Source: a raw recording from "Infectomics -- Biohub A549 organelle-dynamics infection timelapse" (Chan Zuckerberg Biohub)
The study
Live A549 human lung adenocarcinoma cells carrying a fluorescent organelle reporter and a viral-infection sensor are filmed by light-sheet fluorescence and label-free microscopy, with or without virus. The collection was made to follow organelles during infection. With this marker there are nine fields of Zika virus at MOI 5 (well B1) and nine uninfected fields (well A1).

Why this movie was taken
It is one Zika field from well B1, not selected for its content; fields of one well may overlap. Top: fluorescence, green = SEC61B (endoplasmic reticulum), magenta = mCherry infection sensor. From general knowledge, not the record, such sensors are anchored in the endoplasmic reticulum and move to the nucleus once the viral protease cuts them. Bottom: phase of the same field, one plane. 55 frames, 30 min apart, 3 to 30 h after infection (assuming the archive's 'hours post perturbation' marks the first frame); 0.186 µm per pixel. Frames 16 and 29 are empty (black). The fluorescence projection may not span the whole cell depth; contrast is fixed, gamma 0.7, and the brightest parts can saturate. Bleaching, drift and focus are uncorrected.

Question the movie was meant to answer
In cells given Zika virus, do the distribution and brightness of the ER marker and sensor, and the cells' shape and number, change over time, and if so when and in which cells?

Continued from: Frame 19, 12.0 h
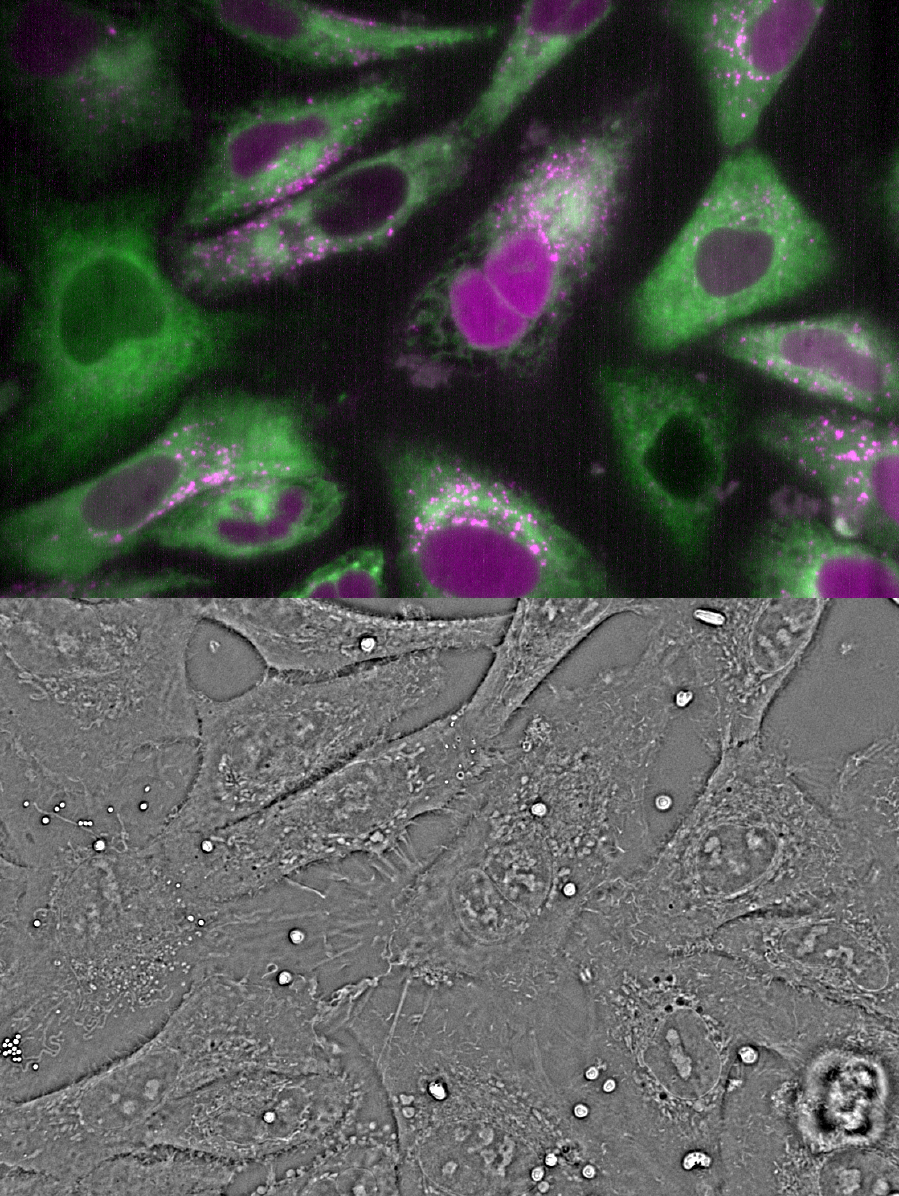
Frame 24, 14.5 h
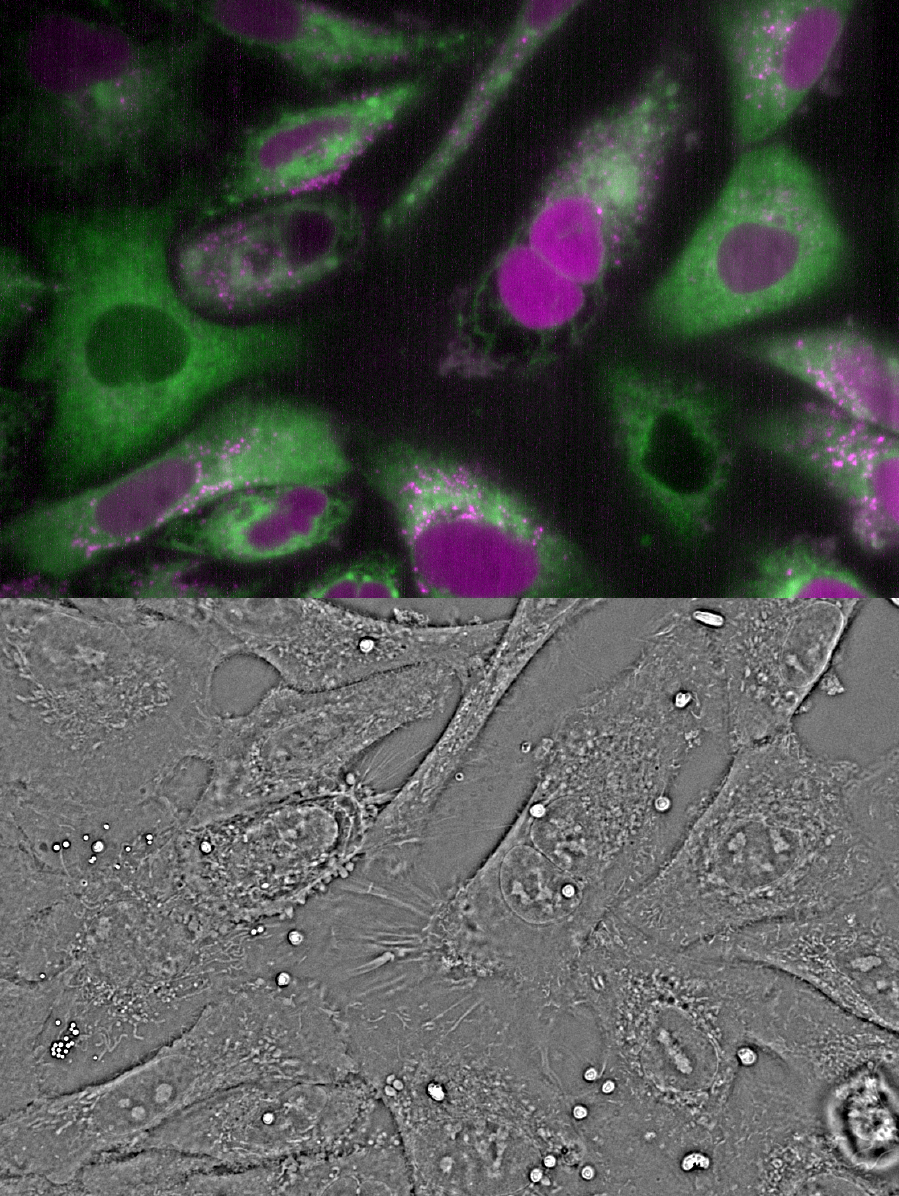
The upper cell is shrinking and reorganising, the clearest change here. It gradually withdraws the tip that touched the slender cell, then its elongated body becomes a thick oval by 14 to 14.5 h. Its ER is dimmer and coarser, broken by dark areas that may be vacuoles, and its nucleus looks smaller and sits at one end. Stress or early death is plausible, but the right-edge cell's recovery warns that contraction alone isn't death. Its nucleus shows no sensor rise, so viral protease isn't a detectable cause. The slender cell thins and extends toward the space it vacated.

The binucleate cell advances, its rear ER reduced to strands around dark gaps. Its nuclei stay strongly mCherry-positive while its cytoplasmic puncta fade; loss of the punctate pool or a change in depth could explain this.

The triangular and large lower-left cells' nuclei become modestly more sensor-positive, broadening the rise, while the dark-centred and large left cells stay negative. This favours cell-specific release, without proving infection.

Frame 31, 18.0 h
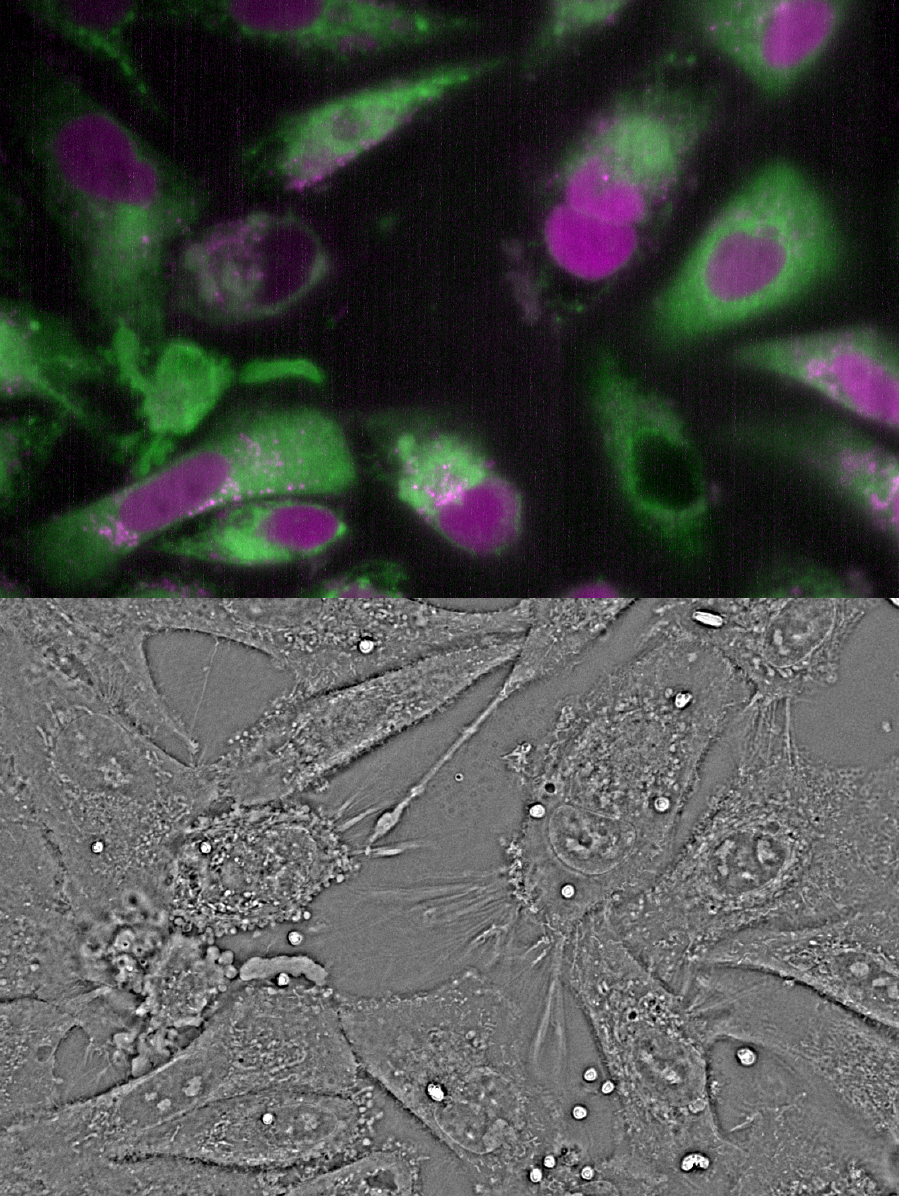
The large left cell leaves interphase and most likely divides, although its nucleus never became sensor-positive. Still spread at 15 h, it is round by 15.5 h and near-spherical at 16 and 17.5 h, with SEC61B filling the body and no nuclear gap, as expected once the nuclear envelope breaks down. At 18 h it becomes two unequal blebbing masses and a detached fragment. Blebbing is common as dividing cells respread, but apoptosis remains possible. Two to three hours round is long beside the first division here, which took under an hour.

ER is also condensing beside sensor-positive nuclei. A compact, rounded ER mass stands ahead of the binucleate cell's nuclei by 16 to 18 h, and the small lower-left cell has another by 17.5 h. Neither uninfected field I compared shows such masses. Zika is known to gather ER into perinuclear replication compartments, increasingly from about 16 h [PMC10754076].

The bottom-centre cell contracts sharply by 16 h but partly respreads by 17.5 h, with ER and puncta packed beside a compact nucleus. The upper cell does not recover: its ER has coarsened into globules, its cytoplasm is packed with granules, and its nucleus stays sensor-negative. The slender cell withdraws, leaving a beaded fibre.

The binucleate and triangular cells strengthen or hold, but the lower daughter's nuclear signal is partly hidden by overlying ER.

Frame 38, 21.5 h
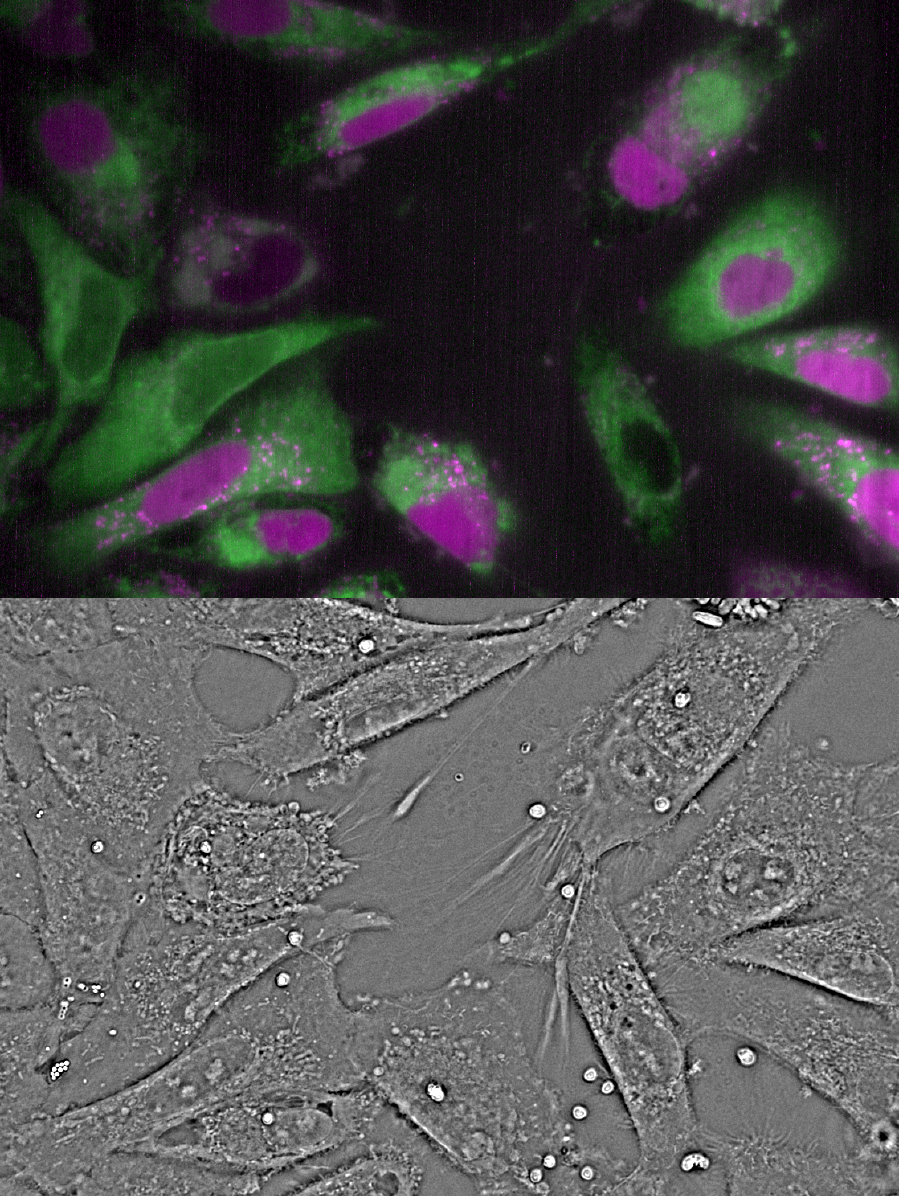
The large left cell's division is complete. By 18.5 h one SEC61B-bright daughter is already flattening with an ER-outlined nucleus, and by 19 h its sister is spread beside the upper-left cell. Both daughters' nuclei remain sensor-negative, so this lineage and the dark-centred cell show no detectable release, though low sensor expression could explain it.

The lower daughter's nucleus is clearly mCherry-positive again from 19 h, emerging from beneath its packed ER brighter than before. The bottom-centre and right-edge nuclei also look stronger, partly because they move into view.

A compact ER mass appears beside the upper-left cell's positive nucleus by 20.5 h, joining those in the small lower-left and binucleate cells. The binucleate cell's is round and about 100 µm² in area, within the 50 to 300 µm² reported for main Zika replication compartments in other cells [PMC10754076]. A viral compartment is therefore plausible, though SEC61B alone cannot identify one.

The binucleate cell pulls forward and stretches between 21 and 21.5 h, leaving one nucleus sharp and the other obscured, probably by depth or overlying ER. The strongly sensor-positive top-right cell leaves its place between 19.5 and 20 h, and a blebbing body then lies at that edge; death is likely, division possible. The upper cell remains granular but attached.

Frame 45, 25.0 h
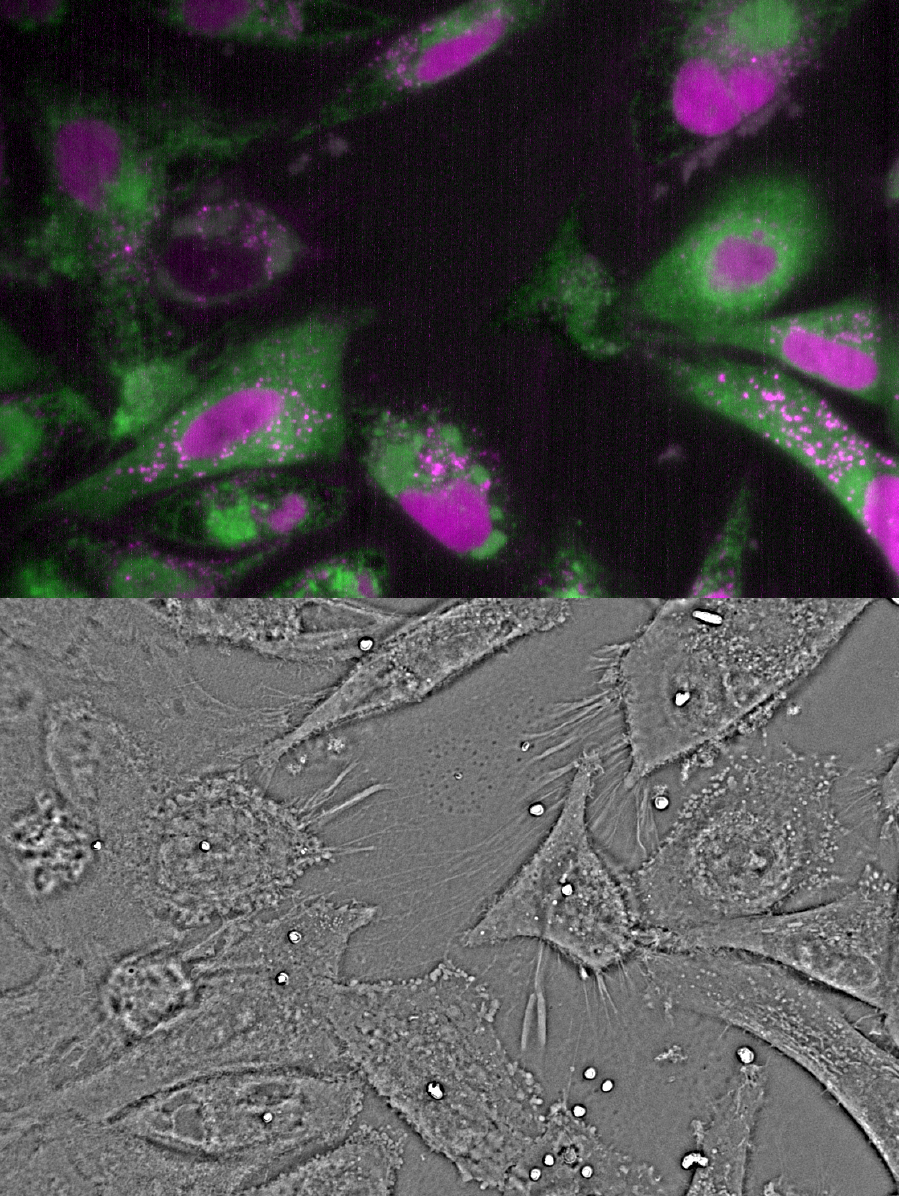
Both SEC61B-bright daughters of the prolonged mitosis collapse about an hour apart, probably dying after the same faulty or stressful division. The daughter beside the large lower-left cell draws in from 22.5 h and is a small, ruffled body on retraction fibres by 23 h. Its sister is still spread then, but by 24 h is a cluster of blebs. Their ER signal fades through 25 h without respreading, as expected if dying cells lose membrane or reporter, though lifting out of focus would also dim it. Neither nucleus became sensor-positive beforehand, so shared mitotic damage fits better than detected protease activity; infection with too little sensor remains possible.

By contrast, most strongly positive cells survive. The binucleate cell's second nucleus reappears bright beside the first by 23.5 h, with the round ER mass still ahead of them, supporting my view that it was obscured. The bottom-centre cell bulges with rounded ER-rich lobes, possibly stress, and the small lower-left cell's positive nuclear area shrinks beside its compact ER mass. The dark-centred cell contracts, then spreads a new front, still sensor-negative.

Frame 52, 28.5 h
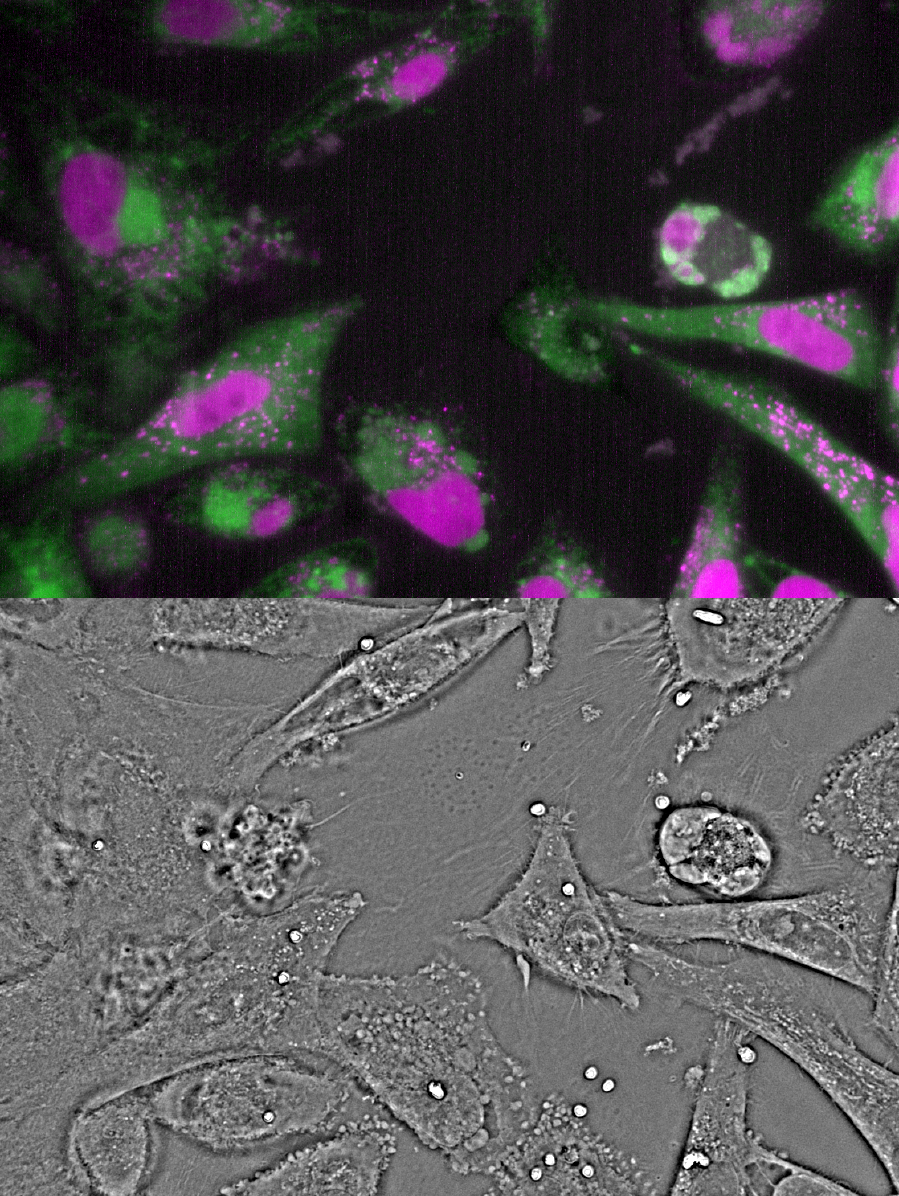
Two more cells die, one clearly sensor-positive and one not, so survival does not follow the sensor. The triangular cell, whose distinct mCherry-positive nucleus had strengthened for over ten hours, is still spread at 25 h. Within half an hour it collapses and loses its grip, and by 26.5 h it is a sphere studded with SEC61B-rich blebs. By 28 h these have become smooth balloons around compact mCherry bodies, possibly nuclear fragments. That sequence suggests apoptosis followed by swelling, perhaps as the membrane begins to fail (secondary necrosis). The granular upper cell rounds and blebs from 26 h, then fades and breaks up, ending its long decline; its nucleus stayed at basal sensor level until it collapsed.

At the lower-left edge another cell rounds up at 26 h and has neither divided nor respread by 28.5 h.

In the upper-left survivor, ER packs into a compact mass indenting a kidney-shaped, sensor-positive nucleus. The small lower-left and bottom-centre cells keep similar masses. In A549 cells Zika replication vesicles and modified ER are known to cluster on one side of the nucleus, at the microtubule-organising centre [PMC13288479], so infection is the likeliest explanation, though unproven. The binucleate cell withdraws toward the field edge, leaving membrane debris.

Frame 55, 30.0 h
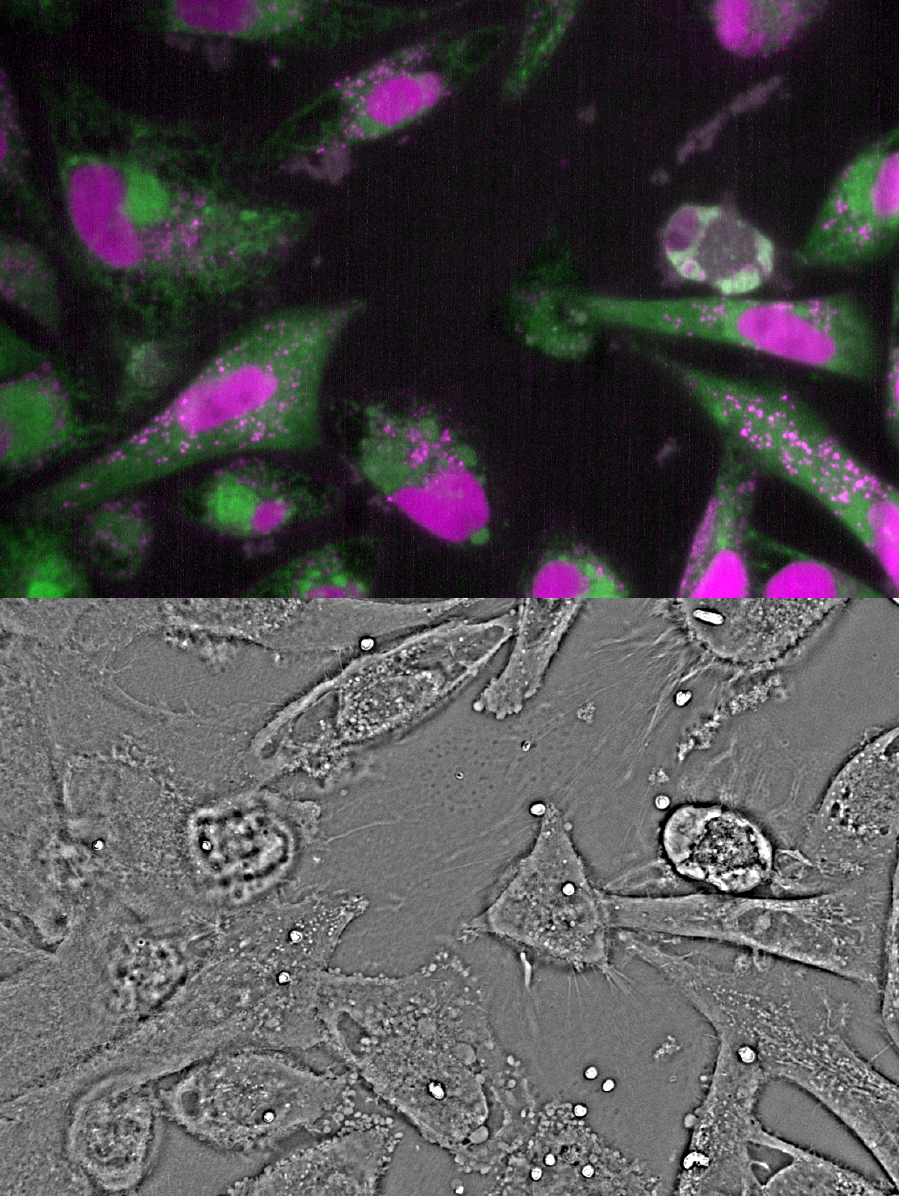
One compartment of the ballooned dead cell empties, but the corpse as a whole does not. mCherry in its largest compact body falls by more than half between 28.5 and 29 h, too abruptly for bleaching, and living nuclei stay bright. The smaller compact bodies and the SEC61B-rich balloons keep their mCherry, and SEC61B itself dims by only about a tenth by 30 h. That body has therefore probably ruptured, or shifted in depth. General leakage through a failed plasma membrane would have emptied the others too, so secondary necrosis is not shown.

The upper-left survivor spreads its ER outward beside the dead neighbour's rounded debris, yet keeps its compact ER mass in the nuclear indentation. The small lower-left cell keeps its mass too, so these are persistent structures, compatible with viral replication compartments, which SEC61B alone cannot identify.

By 30 h most clearly visible nuclei are sensor-positive, roughly three to six times brighter than their cytoplasm; the dark-centred cell remains attached and negative. In uninfected fields of the same age most nuclei are still no brighter than their cytoplasm. The spread of positive nuclei, followed by the ER masses, therefore makes infection the likeliest cause, with neither stained directly. Death occurred with and without detectable release, so sensor activation did not predict it.

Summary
SEC61B marks the ER, where Zika is known to translate its polyprotein and copy its RNA. The sensor probably sits on the same membrane and reaches the nucleus when viral protease cuts it. At 3 h the cells are spread, with mCherry on the ER and in puncta, and weak nuclear signal no stronger than in uninfected cells. They crawl, and one divides by 5 h. Nuclear sensor climbs from about 6 h in two cells, doubling by 9 h, and from 11 to 12 h in several more; by 21.5 h the large lower-left and triangular cells are clearly positive. Compact juxtanuclear ER masses form in positive cells from about 16 to 18 h. The large left cell rounds at 15.5 h and divides by about 18.5 h, and both daughters collapse by 24 h. A cell collapses at 7 h and the positive top-right cell probably dies near 20 h. The positive triangular cell dies from 25 h, and the granular upper cell, never detectably positive, from 26 h.

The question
Yes for distribution, against two uninfected fields. By 30 h most visible nuclei are about three to six times brighter in mCherry than their cytoplasm, while most uninfected nuclei are no brighter than theirs, and a second Zika field shows the same rise and ER masses. Infection is therefore the likeliest cause. The dark-centred cell, the late-dividing lineage and the upper cell showed no detectable release; the first two carried little sensor. Brightness alone is not informative: SEC61B dims about as much without virus, and overall sensor signal also rises after 24 h there. ER condensation is infection-associated. Shape changes include reversible contractions, divisions and about six probable deaths. Migration across the field prevents a reliable trend in cell number. Sensor release did not predict death.

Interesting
1. The binucleate, upper-left, small lower-left and bottom-centre cells build compact ER masses beside their nuclei, one indenting its nucleus (from about 16 h). I saw none in two uninfected fields. Zika is known to concentrate ER this way [PMC10754076], on one side of the nucleus in A549 cells [PMC13288479]. I am fairly confident these are replication compartments. Staining for double-stranded RNA and NS3, then electron microscopy of the same cells, would test this.

2. The large left cell stays round for 2 to 3 h, against under an hour for the first division, and both daughters collapse about an hour apart some five hours after dividing, without nuclear sensor. Inherited mitotic damage is plausible; a viral role is uncertain. Chromosome and p53 reporters with end-point viral staining would test it.

3. The ballooned dead cell loses mCherry abruptly from its largest compact body (28.5 to 29 h), while its smaller bodies and SEC61B-rich balloons keep theirs. This suggests that one compartment ruptured rather than the whole corpse leaking, though a depth change is possible. An impermeant DNA dye plus a caspase reporter, in three dimensions, would establish the order.

